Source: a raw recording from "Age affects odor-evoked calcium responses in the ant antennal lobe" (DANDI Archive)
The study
The authors image the antennal lobe of living clonal raider ants (Ooceraea biroi) by volumetric two-photon microscopy during odour stimulation, and ask whether odour coding differs between young, nurse-like ants (about two weeks old) and older, forager-like ants (about two months old). The collection covers five general odorants and two alarm pheromones at 3% or 48%, plus paraffin oil solvent.

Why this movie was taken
It is one trial of many, not chosen for its content. A 16-day-old worker (clonal line B; ie1-DsRed, ObirOrco-QF2, 15xQUAS-GCaMP6s) was given 48% 4-methyl-3-heptanone, an alarm pheromone, triggered from 2.4 to 7.4 s. GCaMP6s reports calcium in Orco-positive olfactory sensory axons in glomeruli of the right antennal lobe (up lateral, right anterior; the picture may be rotated or mirrored). Top: mean of 4 planes 25-70 µm deep; bottom: 4 planes 85-130 µm deep. Left: fluorescence; right: dF/F against the first 3 volumes (dark grey no change, brighter a rise, black a fall). 40 volumes, 1.21 s apart, 0-47.18 s; 0.385 µm per pixel. Only 8 of 33 planes are used, so some glomeruli are missed. Planes are aligned in x and y only; depth shifts can cause flicker or mottling, and bleaching slow dimming.

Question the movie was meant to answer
Does calcium in the glomeruli change around the odour stimulus, and if so where, when and for how long?

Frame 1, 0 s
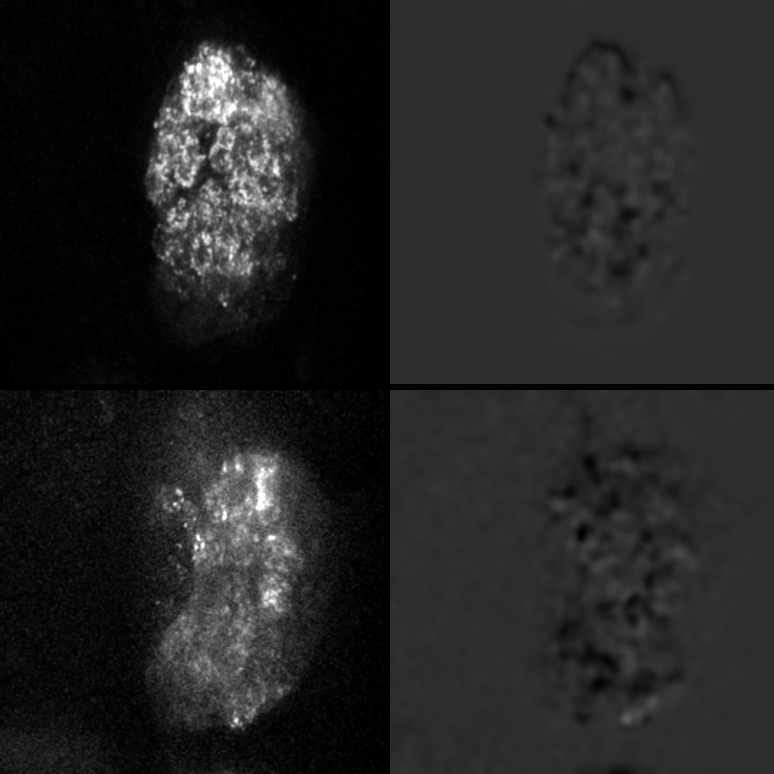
The filmed structure is the right antennal lobe, the ant's first olfactory relay. Sensory neurons in the antenna detect odorants through receptor complexes containing Orco, and their axons end in glomeruli, where they synapse onto projection neurons and local interneurons. In insects generally, axons sharing a receptor converge on the same glomerulus, so an odour becomes a spatial pattern of activity. When spikes reach these terminals, calcium enters and GCaMP6s brightens, so the signal reports sensory input rather than the lobe's output. The alarm pheromone will test which glomeruli receive that input, and for how long. Earlier work in this species found that alarm pheromones activate only a few of roughly 500 glomeruli.

The lobe is now at rest, before odour onset. In the shallow planes, axon terminals fill tightly packed glomeruli, separated by darker gaps that probably hold little labelled axon. The deeper tissue is dimmer and hazier, probably because of light scattering, with a few bright clumps. This resting brightness reflects sensor amount and axon density as well as calcium. The dF/F map shows only fine mottling and a thin bright streak at the deep medial edge, more like slight movement than a glomerular response; this volume also belongs to the baseline.

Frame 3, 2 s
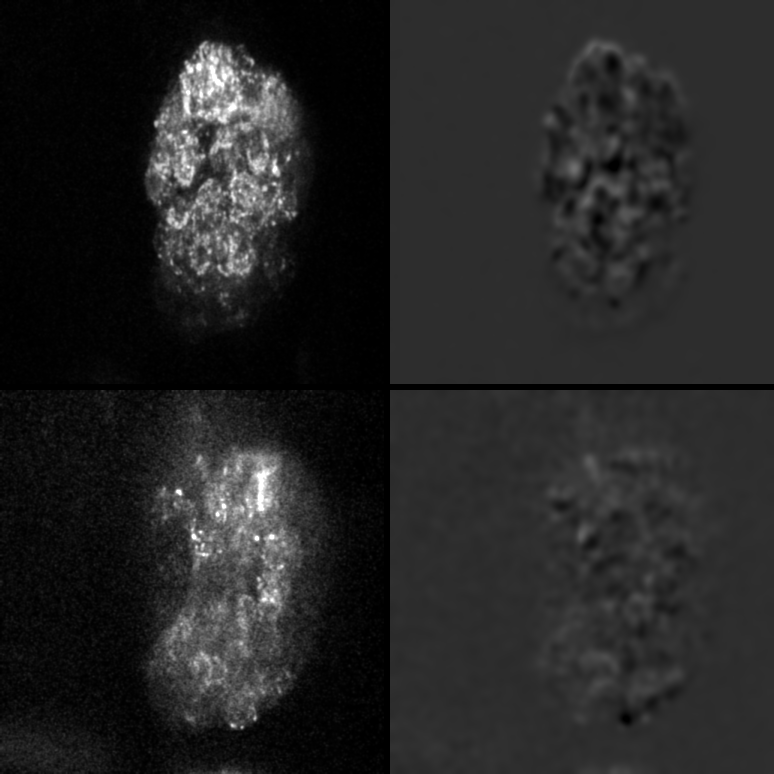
The sensory axons still show no glomerulus-sized calcium rise. This volume falls at about the moment the odour is triggered, and the pheromone probably still has to travel to the antenna and open its receptors before spikes reach the lobe.

The dF/F mottling has strengthened in the shallow planes, but bright and dark specks sit side by side. In the deep planes the pattern partly reverses: the medial edge that was bright at the start is now dark. That fits tissue moving slightly in depth better than calcium entry. This volume is also part of its own baseline, so a small response would be understated.

The shift carries a pair of ring-shaped glomeruli out of the shallow planes, while a ring in the deep medial tissue comes into clearer view. These glomeruli are brighter at the rim than inside. In honeybees, one class of sensory axons ends mainly in the outer region of each glomerulus (PMC4148592); a similar arrangement probably explains these rims.

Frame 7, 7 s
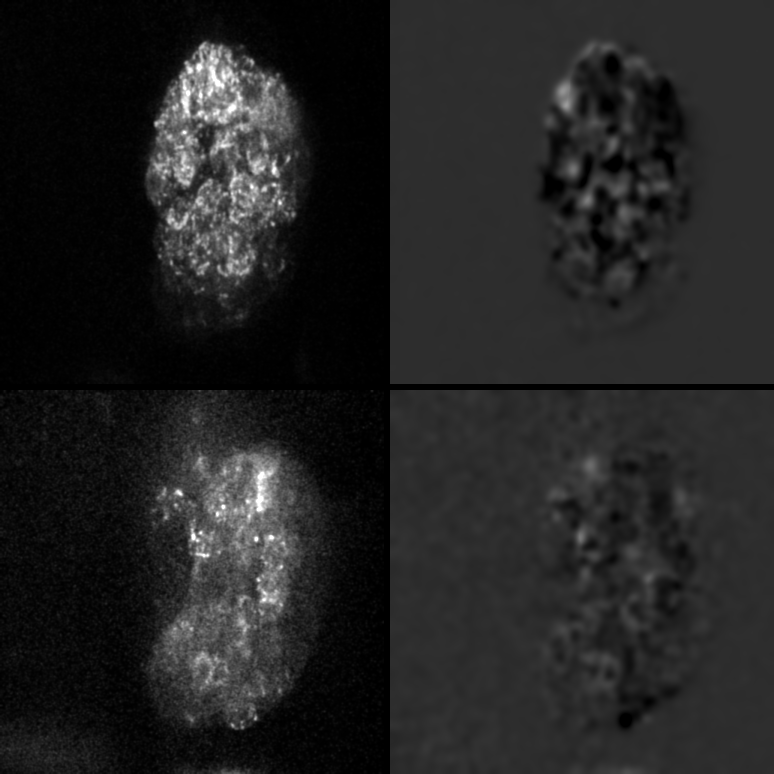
A small group of sensory axon terminals is probably starting to respond to the pheromone. At the posterolateral edge of the shallow lobe, one compact patch rises in dF/F at about 6 s and is clearly brighter at 7 s, while the odour is still being triggered. Unlike the older mottling, it is new, about the size of a glomerulus and growing, as expected if spikes are letting calcium into axons that share a receptor. It appears about 3.6 s after the trigger; odour travel to the antenna probably explains much of that lag, with slow GCaMP6s kinetics adding a little. Its position at the lobe's edge means tissue shift is still possible.

Most other glomeruli show no comparable rise. The posterior and medial shallow patches were present by 2-4 s and change little, so they fit drift better. Darkening along the anterior and posterior margins also grows, probably from movement or bleaching; inhibition of terminals cannot be separated from these. The deep planes show only a weak posterolateral spot, already present by 4 s.

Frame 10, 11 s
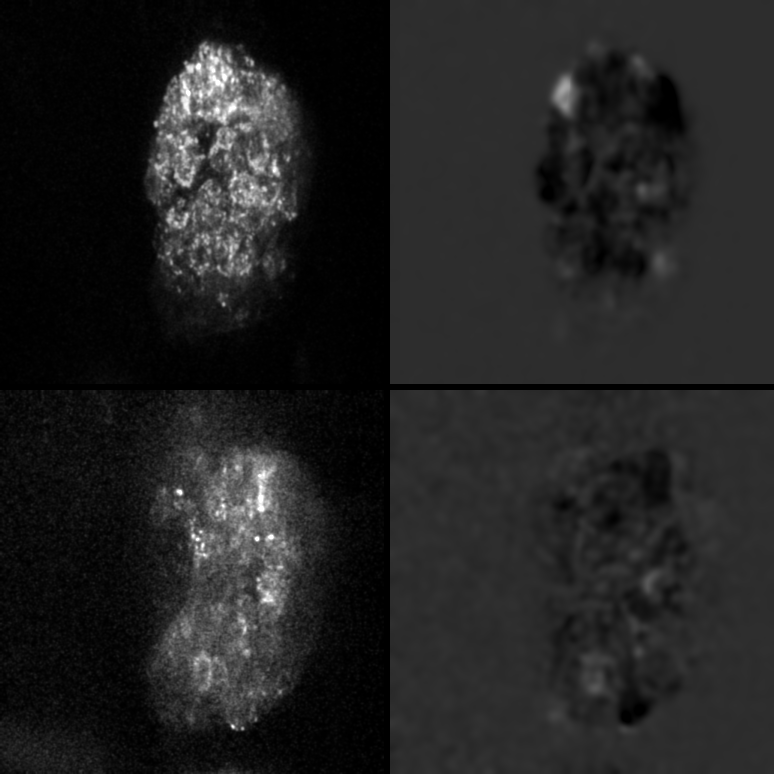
The posterolateral axon terminals probably keep gaining calcium after the odour trigger ends at 7.4 s. Their shallow dF/F patch, about 9 µm across, climbs from about +48% at 7 s to +69% at 10 s and is still about +61% at 11 s. Between 10 and 11 s, most of the surrounding mottling collapses as the lobe briefly returns close to its baseline depth, yet this patch survives. That makes a real glomerular response likely. Lingering pheromone or continued receptor firing probably sustains it, with slow GCaMP6s kinetics adding to the persistence.

A second, weaker group of terminals may be responding at the anteromedial edge. Its dF/F is slightly below baseline at 7 s, back to baseline at 8 s and about +16% at 11 s, inside a faint glomerulus already present at rest. Movement alone should have weakened it as the lobe returned; instead it is then at its brightest, which favours a small, later recruitment.

The deep posterolateral spot is gone by 10-11 s, which favours movement. A deep anterior crescent and medial ring remain, but both had begun to appear around odour onset, so they are too early and weak to call responses. The anterolateral darkening in the shallow planes deepens and outlasts the brief return; because that region was already dimming before the odour, bleaching or displacement is at least part of the cause.

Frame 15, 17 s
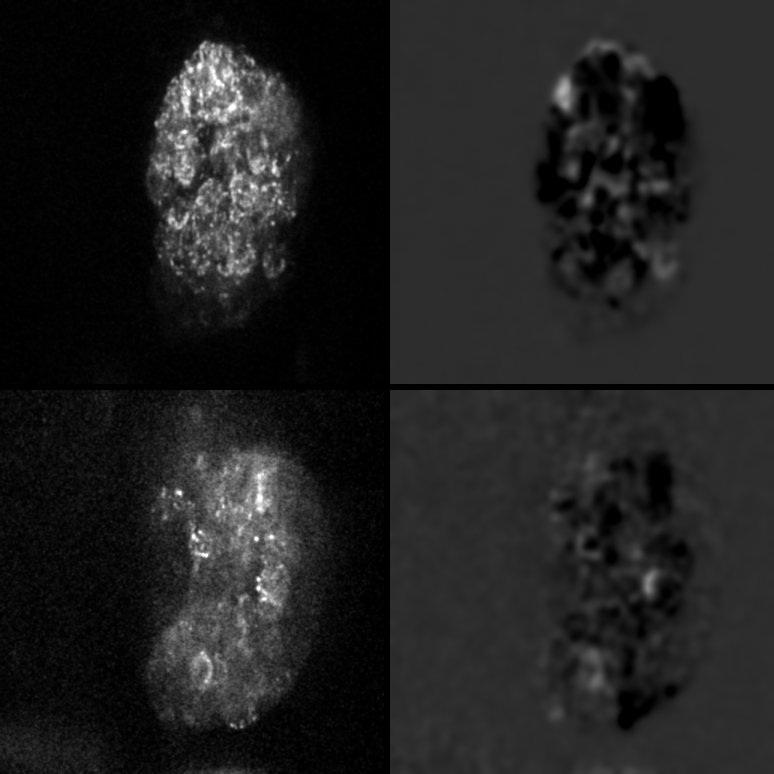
The posterolateral axon terminals probably still hold raised calcium about 10 s after the trigger ended. Their shallow patch reaches its highest level, about +70%, at 13-14 s and has eased only to about +64% by 17 s. GCaMP6s usually decays within a few seconds, so the sensor alone is unlikely to explain this. Lingering pheromone or prolonged receptor firing could: in fruit flies, intense odour pulses leave sensory neurons firing after they end (PMC4994068). A lasting displacement at the lobe's edge could still add to the signal.

No further glomerulus is clearly recruited. Mottling returns across both depths in one step between 11 and 12 s, then changes little, as expected if the lobe moved and settled. The 11 s volume was therefore closer to the baseline position, making its patches the cleaner evidence.

The anteromedial glomerulus stays about +10 to +13% through this interval. Its signal now follows a cup-shaped rim that is easier to see, so movement shapes its outline, but its strength at 11 s still favours a small response. The deep anterior crescent and medial ring strengthen in the same step as the mottling, so they remain weak evidence of calcium entry.

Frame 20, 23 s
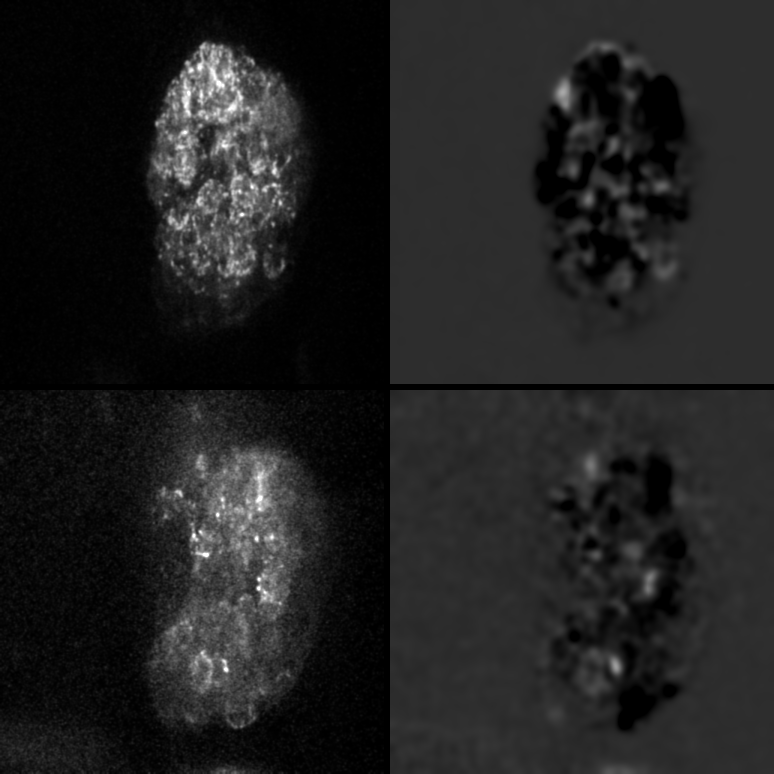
The posterolateral axon terminals are slowly losing calcium but still show strongly raised dF/F almost 16 s after the trigger ended. Their patch falls from about +64% at 17 s to +54% at 23 s, roughly three-quarters of its maximum. GCaMP6s should have decayed by now if calcium had returned to rest, so lingering pheromone or prolonged firing probably keeps calcium up, although tissue displaced at the lobe's edge may contribute. A gradual decline is what a waning input would produce.

In the deep lobe, a small bright spot appears beside the medial ring-shaped glomerulus at about 19 s, is clear by 21 s and persists. It matches a few tight puncta, far smaller than the glomerulus, whose own signal weakens. Meanwhile another rim at the medial edge becomes a fuller ring, and a posterolateral clump sharpens. Several structures changing together, long after the odour, suggest slow drift in depth bringing varicosities and rims into the planes, rather than late recruitment. Local calcium entry at those puncta cannot be excluded.

The shallow anteromedial glomerulus weakens slightly too, and no new glomerulus clearly responds.

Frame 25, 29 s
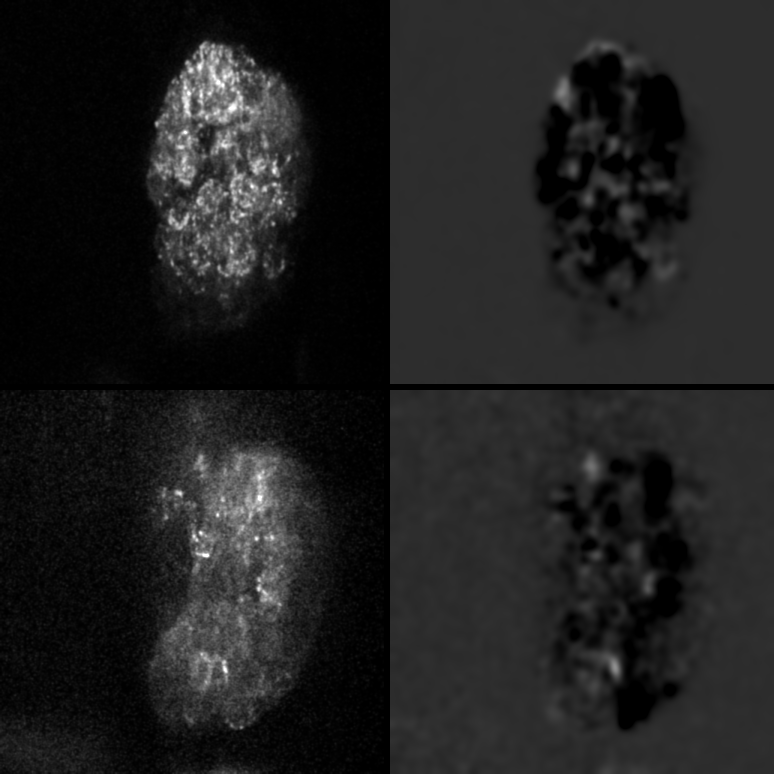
The posterolateral axon terminals continue back toward rest. Their shallow patch falls from about +54% at 23 s to +36% at 29 s, half its maximum, almost 22 s after the trigger ended. A gradual decline is expected if pheromone clears and receptor firing wanes. Part of the drop comes in one step at 25 s, when the whole lobe shifts and dims a little, so movement contributes too.

At 25 s much of the mottling at both depths briefly collapses and the deep posterolateral spot vanishes; they are back by 28-29 s. Such a reversible change across many structures fits the lobe returning toward its baseline depth and settling again, much as at 11 s. The posterolateral shallow patch stays near +39% through it. The anteromedial glomerulus brightens to about +9% at the same moment, as at 11 s, before falling nearly to baseline by 29 s. Signals that persist or strengthen as the lobe returns favour real calcium rises, strong in the first and small in the second.

Beside the deep medial glomerulus, the bright puncta lose about half their dF/F during the return, then lengthen into a streak and part of a curved rim by 29 s, while the neighbouring ring's outline changes. This strengthens the drift explanation over late recruitment. No new glomerulus clearly responds.

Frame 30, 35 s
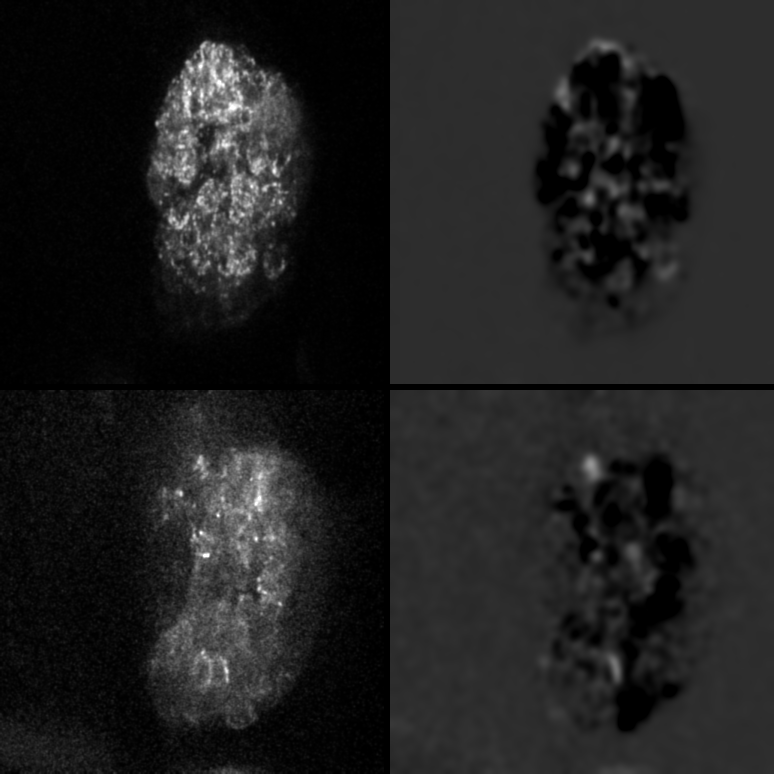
The posterolateral axon terminals continue their slow return toward rest. Their shallow dF/F patch is fainter and smaller than at 29 s but still about +26%, nearly 28 s after the trigger ended. That gradual loss fits pheromone clearing and receptor firing waning, though bleaching and drift could produce part of it.

The deep axons show no convincing late recruitment. The anterior crescent stays weak while a small patch just lateral to it is now the brighter of the two, and the posterolateral spot strengthens from 31 s through 35 s. The curved rim beside the medial glomerulus thins over the same period. Because neighbouring structures trade brightness long after the odour, and the posterolateral spot follows a clump of axons that was already visible, another small depth shift is the likeliest cause. Local calcium entry in that clump remains possible.

The shallow anteromedial glomerulus is back at its baseline level; the rim still visible there reflects its resting axons rather than continuing input.

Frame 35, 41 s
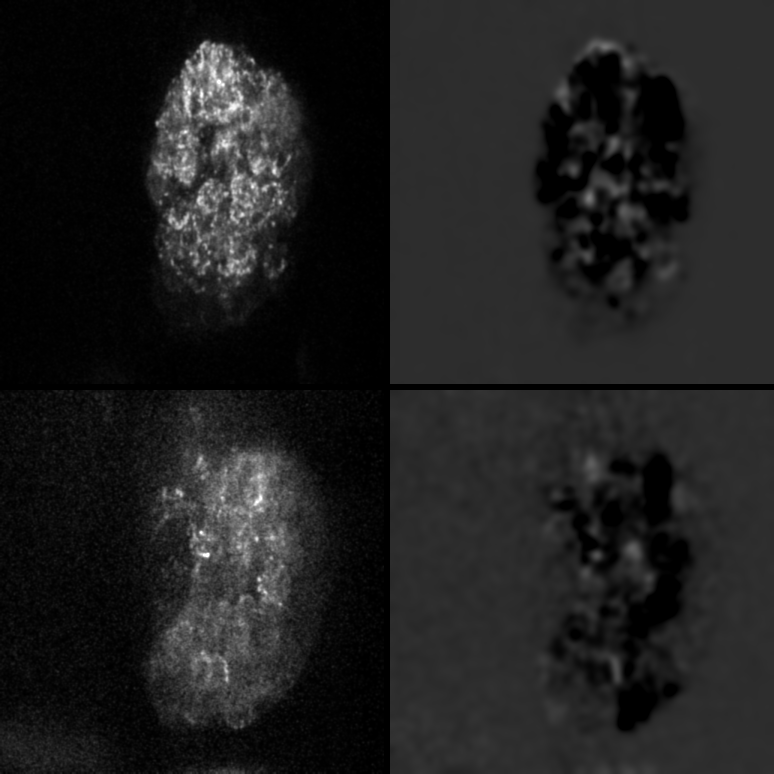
The posterolateral axon terminals in the shallow lobe are approaching rest but have not reached it. Their dF/F patch is about +17% at 41 s, a quarter of its maximum, almost 34 s after the trigger ended, while the lobe as a whole has dimmed by about 15%. Waning receptor firing as the pheromone clears remains a plausible cause of this slow loss. Bleaching and drift also matter, because other structures with no clear odour response fade too, and bleaching would make the remaining signal look smaller than it is.

The deep posterolateral spot, which strengthened up to 35 s, declines from about 36 s and is less than half as strong by 41 s, together with its clump of axons. A late burst of calcium could do this, but the paired medial rims dim over the same period, while the puncta and thin process just posterior and medial to the clump stay about the same. Such mixed changes fit another slow shift in depth. The shallow anteromedial glomerulus sinks slightly below its baseline with the rest of the lobe. No new glomerulus clearly responds, and the lasting dark anterior margin still cannot be read as inhibition.

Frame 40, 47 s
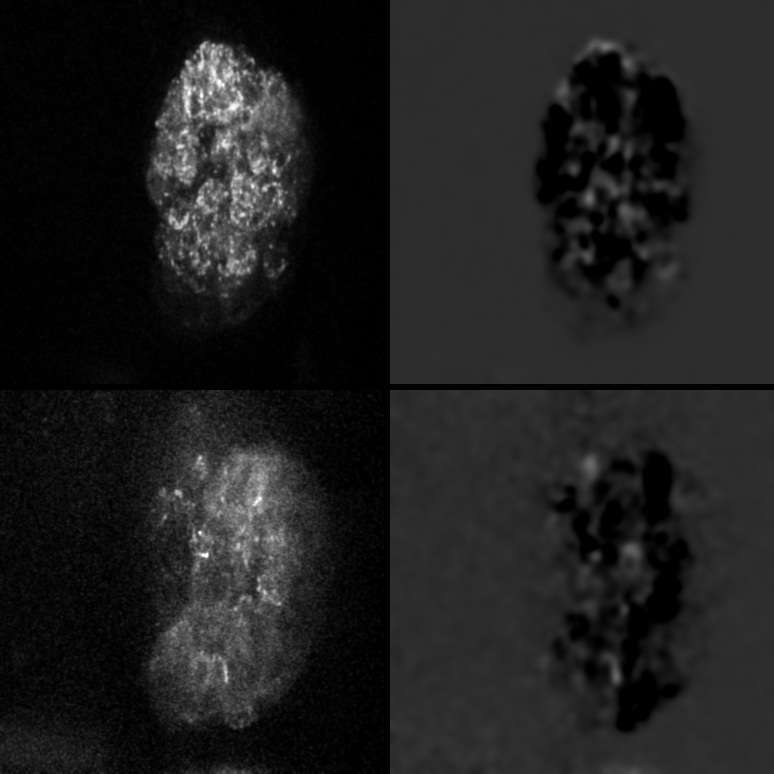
The posterolateral axon terminals in the shallow lobe still hold a small signal at the end of the trial, almost 40 s after the trigger ended. Their dF/F patch has levelled off at about +14 to +18% since 41 s, while the rest of the shallow lobe barely changes. Either calcium is not quite back to rest or a small displacement at the lobe's edge remains.

In the deep lobe, the posterolateral spot recovers slightly from 42 s instead of continuing to fade. Farther medially, the posterior member of the paired rims dims while its anterior partner brightens again at 46-47 s, and the dark band along the anterior side extends inward from about 42 s. These opposing changes between neighbours suggest continuing slow drift in depth, probably with some bleaching, rather than renewed input or inhibition.

Overall, the strongest candidate for a pheromone response is the posterolateral shallow patch, rising at about 6 s, peaking near +70% at 13-14 s and falling to half by about 30 s. The anteromedial shallow glomerulus is a weaker, later candidate. Such sparse activation agrees with earlier work in this species, but one drifting trial cannot establish the number of responding glomeruli.

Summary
Orco-positive sensory neurons carry odour signals from the antenna into antennal-lobe glomeruli. Spikes let calcium enter their terminals, and GCaMP6s reports this input. At 0-2 s the lobe was at rest, with only mottling from probable depth movement. The alarm pheromone was triggered from 2.4 to 7.4 s. One glomerulus-sized group of terminals at the shallow posterolateral edge, about 9 µm across, began to brighten at about 6 s and reached +48% at 7 s. It rose to +69% by 10 s, after the trigger ended, and peaked near +70% at 13-14 s. It then declined steadily, to about +54% at 23 s and half its maximum by 30 s, levelling off near +17% at 41-47 s. A second glomerulus at the shallow anteromedial edge rose weakly, to about +16% at 11 s, and was back at baseline by about 35 s.

Most other glomeruli showed no comparable rise. Late changes at the deep medial rims and puncta (19-35 s) and in a deep posterolateral clump fit slow drift in depth. Darkening, mainly along the anterior side, persisted to the end; bleaching, displacement and inhibition cannot be separated.

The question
Yes, with limits. Calcium very probably rose in one shallow posterolateral glomerulus, about 3.6 s after the trigger began, and stayed high beyond its end. The 0 and 2 s frames lack the patch, 7 s shows its rise, and 11 and 25 s are the best evidence, because the lobe briefly returns toward its baseline depth, the mottling collapses and the patch survives. The anteromedial glomerulus probably responded weakly from 8-11 s: it too stands out at 11 and 25 s. In a second pheromone trial of the same ant, both places brighten again with a similar onset and slow decay. The end time is uncertain, since drift and bleaching affect the tail. No deep glomerulus responded convincingly. In the same ant, isopropanol brightens the deep lobe by more than 70%, so a strong deep response would have been visible. Small responses could be hidden by movement, a baseline that is itself moving, or the unseen planes, so this trial cannot establish how many glomeruli respond.

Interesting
1. The posterolateral signal outlasts the trigger by more than 20 s. This could reflect lingering pheromone or prolonged receptor firing, extending the alarm signal; intense odour pulses do prolong sensory firing in fruit flies (PMC4994068). The same ant's second pheromone trial decays slowly too, whereas with isopropanol this place is back near baseline by about 35 s, so slow sensor decay is not the main cause. Confidence that a calcium rise occurred is high; that calcium stayed high, moderate. Solvent trials, a photoionisation detector for odour clearance, a calcium-insensitive reference label with three-dimensional registration, and antennal recordings would separate these causes.

2. The posterolateral place also brightens, within a lobe-wide rise, when this ant is given isopropanol. Its sensory neurons may therefore not be tuned only to the pheromone, or light from active neighbours may spill into it. Confidence is low. Testing several odours at lower concentrations in registered volumes would tell.

3. Several glomeruli have bright rims and dim cores, clearest in the deep medial rings. Sensory axons may concentrate in the outer region, as one class does in honeybees (PMC4148592), leaving the core to other neurites. Confidence is moderate, because resting brightness also depends on calcium and sensor amount. Staining axons, synapses and projection neurons in fixed lobes would test this.

4. The anterior side darkens persistently, including a deep axon-rich streak. Presynaptic inhibition could lower terminal calcium, but the anterolateral dimming begins before the odour, so bleaching or displacement is likelier; confidence in inhibition is low. A reference label, no-odour trials and GABA-receptor blockers would test it.

